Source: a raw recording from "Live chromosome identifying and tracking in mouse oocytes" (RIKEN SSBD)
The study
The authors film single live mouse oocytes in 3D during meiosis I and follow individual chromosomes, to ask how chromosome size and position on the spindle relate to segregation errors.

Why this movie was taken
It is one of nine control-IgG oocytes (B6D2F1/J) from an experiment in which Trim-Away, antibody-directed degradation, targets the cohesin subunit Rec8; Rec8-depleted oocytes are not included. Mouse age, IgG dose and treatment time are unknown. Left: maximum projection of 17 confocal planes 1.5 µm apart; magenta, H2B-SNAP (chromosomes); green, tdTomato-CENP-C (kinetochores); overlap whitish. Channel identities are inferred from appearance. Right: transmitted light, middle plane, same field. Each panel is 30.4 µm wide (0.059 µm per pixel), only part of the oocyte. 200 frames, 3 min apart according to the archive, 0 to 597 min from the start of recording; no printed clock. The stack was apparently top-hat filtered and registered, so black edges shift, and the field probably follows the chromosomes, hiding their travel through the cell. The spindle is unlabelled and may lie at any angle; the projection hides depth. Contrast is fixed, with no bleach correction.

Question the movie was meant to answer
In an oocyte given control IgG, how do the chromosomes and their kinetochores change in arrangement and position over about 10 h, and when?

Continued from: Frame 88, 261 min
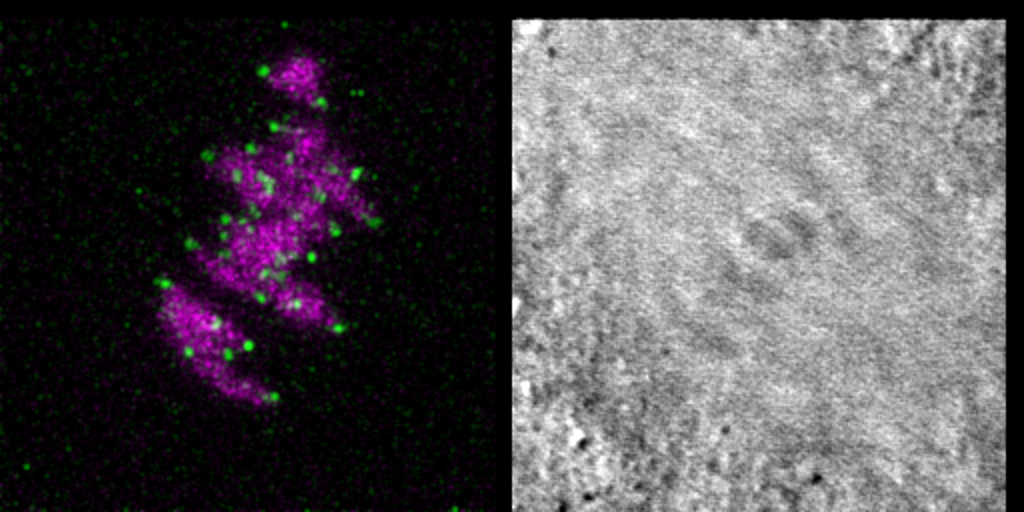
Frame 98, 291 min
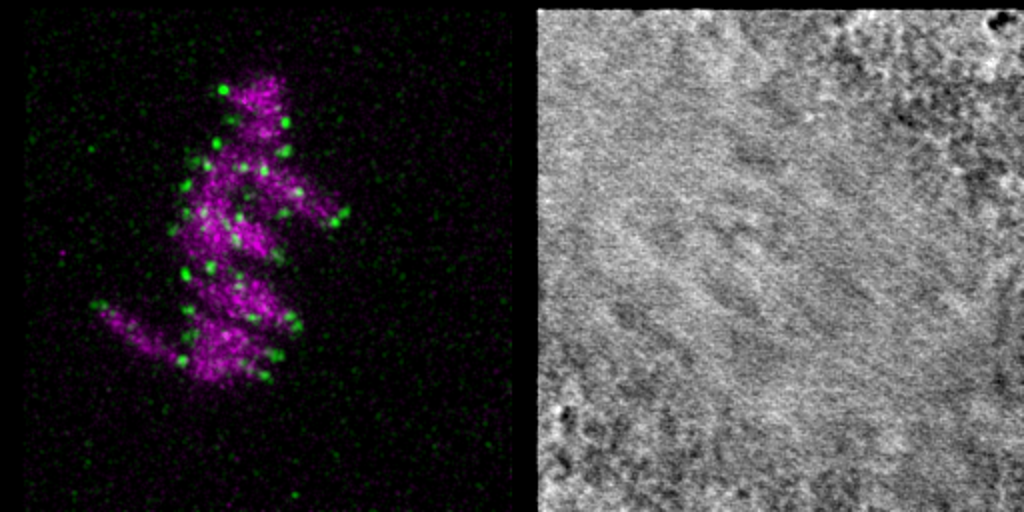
The spindle is now aligning the bivalents into a more regular equatorial belt, though not all have arrived. The gap isolating the lower group closes between 276 and 282 min, and by 291 min most bivalents form a column about 18 to 19 µm long. Many CENP-C spots line its two opposite faces, as expected if homologous kinetochores are pulled toward opposite poles while crossovers and arm cohesion hold the pairs together.

Two slender bivalents still extend beyond opposite faces. One stands out alone from 267 min, then moves back until its inner part overlaps the belt by 282 to 285 min. The other emerges as the lower group merges; by 291 min it is about 6 µm long, with CENP-C near both ends and only its inner end reaching the belt. Both look stretched, so they are probably bioriented but off-centre. Unequal pulls could cause this, and tilt may exaggerate it.

Transmitted light still shows a granule-poor zone along the bivalents' long axis. This remains late prometaphase, with no homologue separation.

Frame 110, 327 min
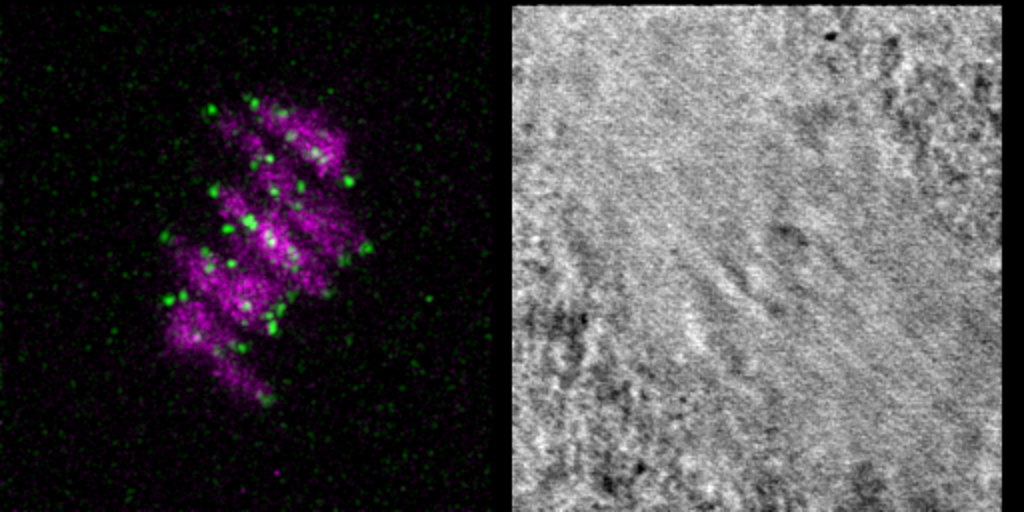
The oocyte is bringing its off-centre bivalents into the equatorial belt, but alignment is still unsettled. The slender bivalent beyond the lower group stays out until 315 min, about 6 µm long. By 318 min it has been drawn into that group, shrinking the span across this end of the belt from about 11 to 6 µm. From 324 min a bivalent extends from the opposite face there, with CENP-C at its tip. It could be the same bivalent overshooting or a neighbour displaced, as unequal pulls on homologous kinetochores would allow; tilt could contribute.

The other outlier stays out through 321 min, with CENP-C near both ends about 6 µm apart, but by 327 min it lies alongside neighbours reaching nearly as far. The belt shortens slightly, from about 18 to 17 µm, and keeps much the same angle to the bivalents' shared axis. Streaks along that axis in the granule-poor zone are probably spindle fibres. No homologues have separated, about 5 h after envelope breakdown, consistent with intact arm cohesion resisting tension in late prometaphase.

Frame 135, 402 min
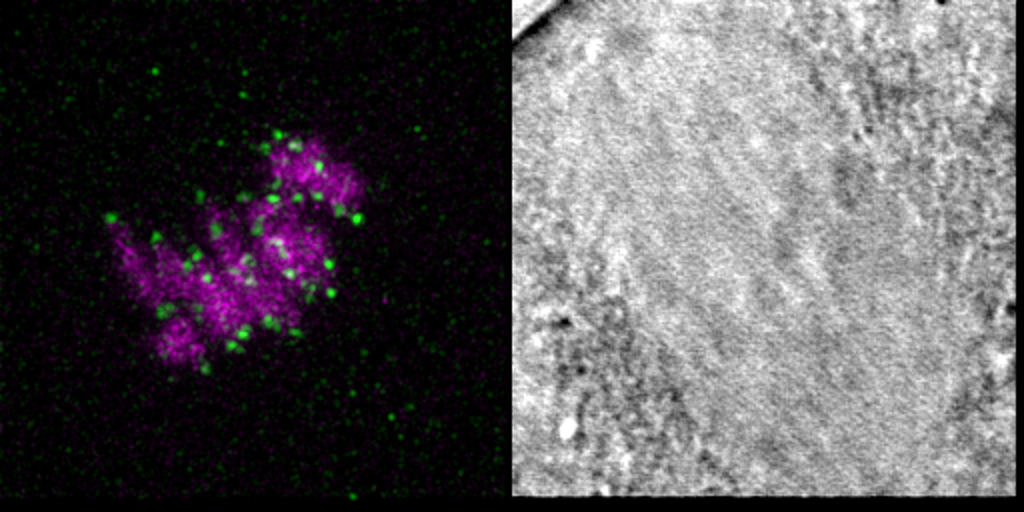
The spindle may be edging toward the cortex, axis first, while still correcting off-centre bivalents. The oocyte surface enters the field as a trace around 348 to 354 min, about 19.5 µm from the belt's centre and roughly in line with the bivalents' shared axis. At 402 min it is still about 18.5 µm away, so its farther reach into the field is partly drift of the field, and the true approach is no more than about 1 µm. In other mouse oocytes, the spindle relocates to the cortex before anaphase I (PMC6168559); that may be starting here.

Bivalents keep leaving and rejoining the belt. The lower one beyond the far face is drawn in by 351 min. An upper one then extends toward the cortical side, stands alone at 366 min with CENP-C at both ends, about 5 µm apart, and is back against its neighbours by 378 min. Another still reaches out on that side at the lower end at 402 min. Unequal pulls on bioriented homologues could explain this.

The belt is curved rather than a tight plate, with no homologue separation over 6 h after envelope breakdown.

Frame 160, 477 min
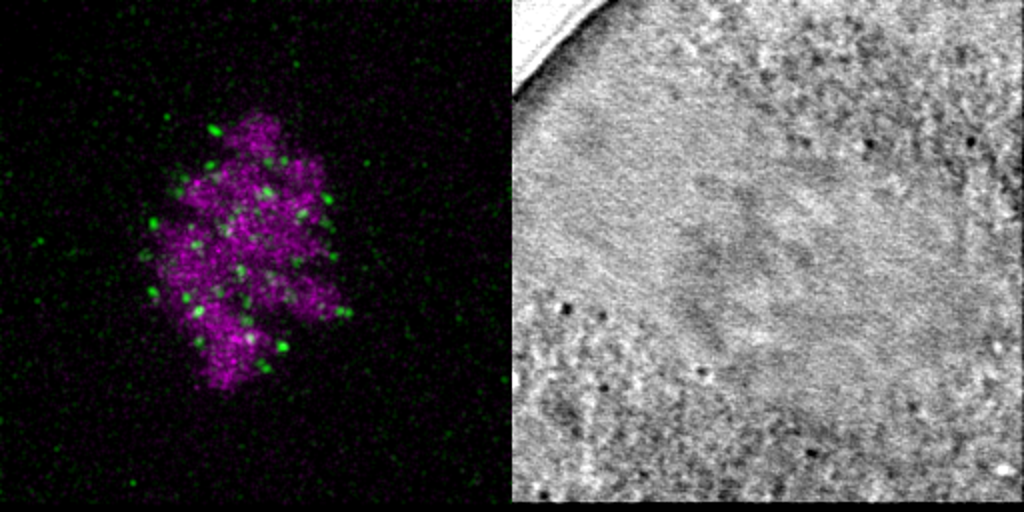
The spindle now carries the bivalents toward the cortex. The distance from the belt's centre to the oocyte surface falls from about 18.5 to 16 µm, mostly between 429 and 450 min. Field drift alone cannot shorten that distance, so this is firmer evidence of migration than the slight approach by 402 min, although tilt may contribute. The belt also turns by roughly 30° in the image plane, leaving the bivalents' shared axis oblique to the nearest cortex rather than pointing straight at it.

Alignment improves without settling. The belt straightens and narrows from about 11 to 8 or 9 µm by 417 to 435 min, then broadens again to about 11 µm by 453 and 477 min, perhaps through tilt or renewed uneven pulling. The slender bivalent reaching out at the lower end on the cortical side is last distinct at 438 min. The uppermost bivalent stands apart from about 447 to 471 min, then abuts its neighbours at 477 min.

CENP-C still lines opposite faces, with continuous chromatin between them. Nearly 7.5 h after envelope breakdown, homologues therefore show no clear separation, and arm cohesion is probably still intact.

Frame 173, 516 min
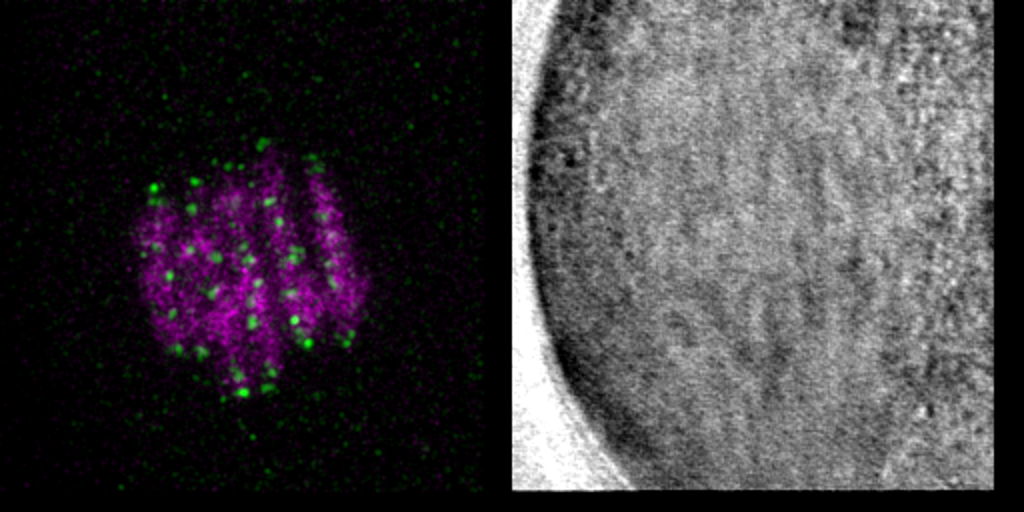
The spindle turns and tips while drawing nearer the cortex, with its bivalents still apparently joined. Between 489 and 516 min the layout of the whole chromosome set rotates by about 60 to 70° in the image plane, and the direction of the nearest surface turns the same way by about 55°. Oocyte rotation or field drift could therefore explain most of the in-plane turn. The bivalents' shared axis appears to swing farther, by over 100°, probably because the spindle also tips in depth: at 492 to 501 min the bivalents look short and rounded, with CENP-C scattered among them, and from 504 min they lengthen again side by side. By 516 min the axis lies nearly parallel to the nearest cortex in projection, and the axis-first approach suggested at 402 min has not persisted.

The belt's centre comes from about 16 to 14 µm of the surface, supporting continued migration.

Across its axis the belt shortens from about 16 to 13 µm as slender bivalents line up. One edge strand spans about 11 µm with CENP-C along it; two overlapping bivalents, increased stretching or early anaphase could explain this. Without a chromatin-free gap between two kinetochore sets, homologue separation is not established about 8 h after envelope breakdown.

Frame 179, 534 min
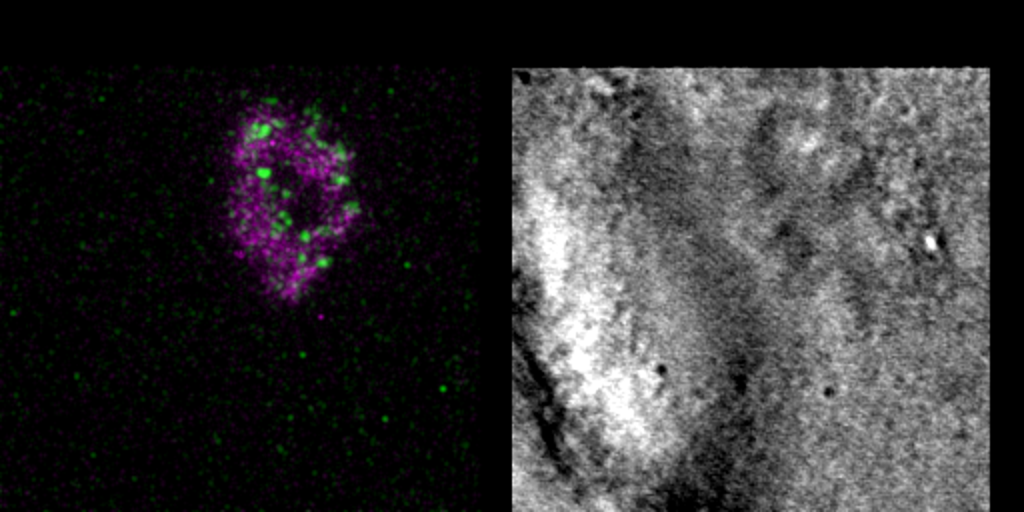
The oocyte enters anaphase I and swings its spindle so that one chromosome set faces the cortex, and it is now probably finishing polar body extrusion, about 8 h after envelope breakdown. By 519 min the chromosomes lengthen from about 14 to 20 µm along the spindle axis, with many CENP-C spots toward the ends. By 522 min a chromatin-free gap separates two sets, and their centres are about 17 µm apart at 525 min and 20 to 21 µm at 528 min. The long strand at 516 min was therefore probably imminent or early anaphase.

Separase presumably cleaved arm Rec8, resolving crossovers and letting spindle forces part the homologues. No chromosome is evident stranded between the sets, though cropping limits this check.

The line joining the sets runs nearly parallel to the nearest surface at 519 min but turns by about 75°, to nearly perpendicular, by 525 min. The chromosome arms turn with it. The nearby surface does not turn along with them, so oocyte rotation alone is unlikely. A surface indentation appears level with the gap between the sets from 522 min, and a boundary develops. In other mouse oocytes, anaphase I spindles not perpendicular to the cortex furrow unusually early (PMC6168559). By 531 min the cortical set lies mostly beyond the boundary, likely in the polar body, and by 534 min it has left the field. The set probably retained by the oocyte compacts into a ring about 8 by 12 µm, with its chromosomes merging around a chromatin-poor centre.

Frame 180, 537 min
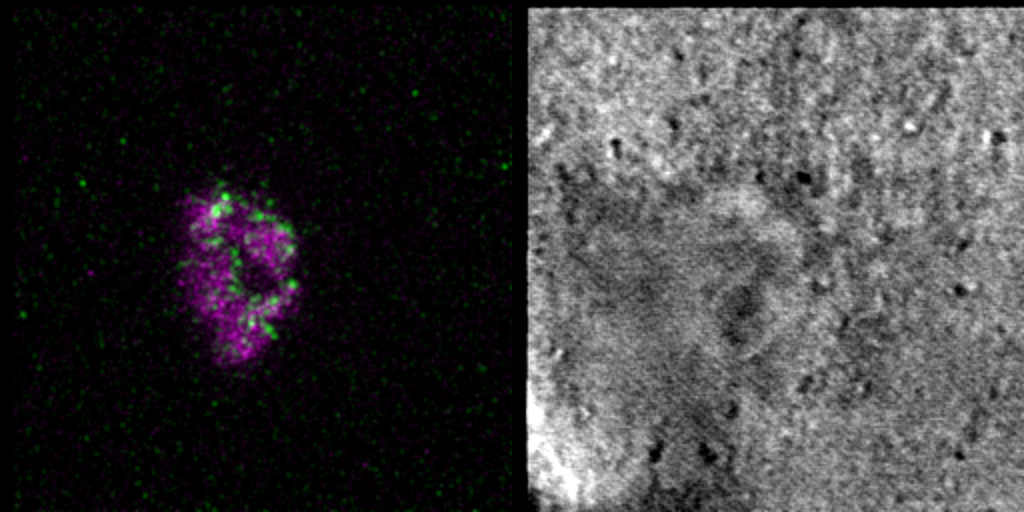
The chromosomes kept by the oocyte are still compacting at the end of meiosis I. The set shortens slightly, from about 12 to 11 µm, while staying 7 to 8 µm wide, and its chromatin-poor centre shrinks to about 2 µm. Probably the shortening spindle is gathering the chromosomes at its pole as they pack together. Tilt could also shorten the ring, and 3 min is too brief to separate the two.

CENP-C lies mostly on the rim facing the granular cytoplasm and around the central opening, while the side toward the division boundary is mainly H2B. This fits kinetochores leading homologues to the oocyte-side pole with arms trailing, and supports this set being the retained one.

Transmitted light shows a granule-poor zone with faint streaks on the boundary side, possibly residual spindle midzone. The pale region near the boundary, partly cropped, remains about 14 to 15 µm away, so its shift within the field is mostly registration. The partner set stays out of view.

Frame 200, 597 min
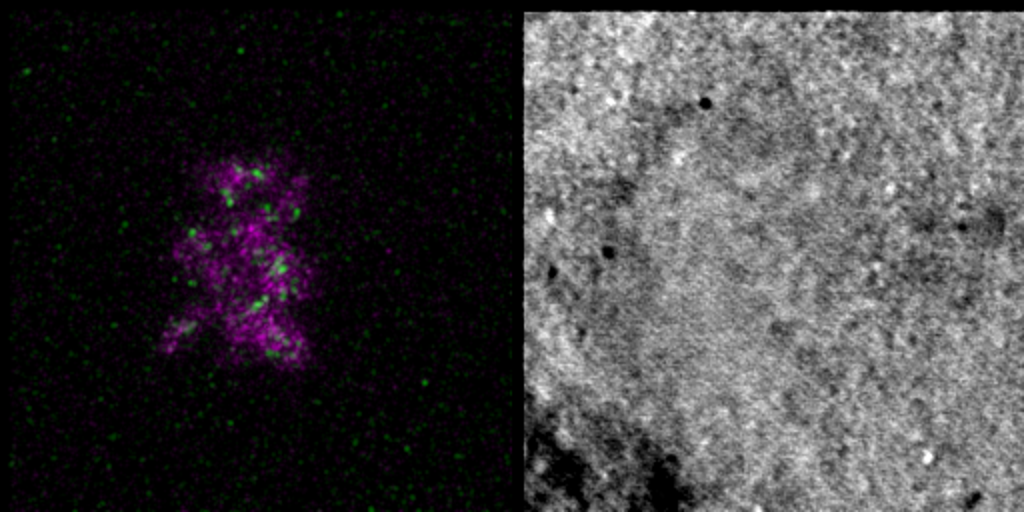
The oocyte finishes packing its retained chromosomes at the end of meiosis I, then loosens them, probably as it enters meiosis II without forming a nucleus. The ring's opening closes by 546 min, and by 558 min the set is a slab about 9 µm long and 5 µm thick. The closure may partly be the ring turning edge-on. CENP-C lines the face away from the division boundary through 576 min, supporting kinetochore-led movement to the oocyte-side pole. The granule-poor zone on the other face is probably the spindle midzone.

The slab begins to thicken at about 579 min and reaches 7 to 8 µm by 588 min, with CENP-C appearing away from that face. It loosens fastest in the last 9 min, as H2B dims and spreads, and by 597 min it is an irregular cluster about 13 by 9 µm, with one CENP-C-bearing body projecting. Tilt could broaden the slab but would not easily produce these lobes. New microtubules around the chromosomes probably spread them, with the granule-poor zone now overlapping the set; chromatin decondensation is less likely, since no envelope appears. Recording ends before any metaphase II plate.

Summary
Cdk1 activity normally dismantles the oocyte nucleus and condenses the chromosomes. Microtubules then orient bivalents held together by crossovers and arm cohesin until separase cuts that cohesin. This oocyte begins with an intact germinal vesicle and clustered centromeres. The envelope breaks down between about 21 and 27 min, and the chromatin draws inward slightly, then resolves into bivalents by 78 to 87 min. These form an open ring with many kinetochores facing inward, probably around a microtubule ball. They gather into a band by 153 min, which holds to 165 min, spread again by 177 to 189 min, and then stretch with CENP-C at opposite ends, implying biorientation. Congression follows at 222 to 234 min, and a loose belt forms by 291 min. Individual bivalents keep leaving and rejoining it while the belt approaches the cortex, clearly from about 429 min. Anaphase I begins between about 516 and 522 min. The axis between the two sets swings from nearly parallel to the cortex to nearly perpendicular by 525 min, and one set probably enters a polar body by 531 to 534 min. The retained set compacts into a slab by 558 min and loosens by 597 min, probably entering meiosis II.

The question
The movie answers this partly. The order of arrangements is clear: clustered chromatin (0 min), an inward-facing ring (87 min), a transient band (153 to 165 min), stretched bivalents with CENP-C at opposite ends (189 to 234 min), a loose curved belt (291 to 402 min), two separating sets (522 to 528 min), and a retained cluster (597 min). No homologues clearly separate before about 516 min, as expected if Rec8 remains intact, though Rec8 was not imaged. Positions are less certain: projection hides depth, the field follows the chromosomes, and the spindle is unlabelled. Segregation accuracy cannot be judged, because chromosomes were not counted in both sets. One control also cannot show the effect of Rec8 loss.

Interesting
1. Bivalents leave and rejoin the belt for hours, so it never becomes a lasting tight plate. At 402 min one still reaches toward the cortex, led by CENP-C. Unequal or unstable kinetochore attachments could cause this. I am fairly sure of the excursions, less of their cause. Tracking every kinetochore in 3D with labelled microtubules, with and without Aurora B/C inhibition, would test it.

2. The spindle axis turns by about 75° between 519 and 525 min, during anaphase, from nearly parallel to the cortex to nearly perpendicular. Another control oocyte from the same day does the same within about 9 min of its sets parting. The turn at 489 to 516 min is different: most of its in-plane part could be oocyte rotation, with the spindle also tipping in depth. Other work finds most mouse oocytes starting anaphase I with the spindle perpendicular to the cortex (PMC6168559), whereas rotation from parallel is well established in meiosis II (PMC8448345). Confidence is fairly high for the anaphase turn in projection and low for its mechanism. Whole-oocyte 3D imaging with spindle and cortex labels, plus actin inhibition, would test it.

3. CENP-C lines condensing chromatin at 33 to 39 min and fades to about half by 78 to 87 min, while kinetochore spots stay bright from 51 min. Two other control oocytes show the same rise around envelope breakdown and the same later fall, so noise or bleaching is unlikely to explain it. CENP-C may bind chromosome arms transiently, though overexpression could exaggerate this. Confidence is moderate to high for the pattern, low for endogenous CENP-C doing the same. Staining endogenous CENP-C in timed, fixed oocytes would check this.

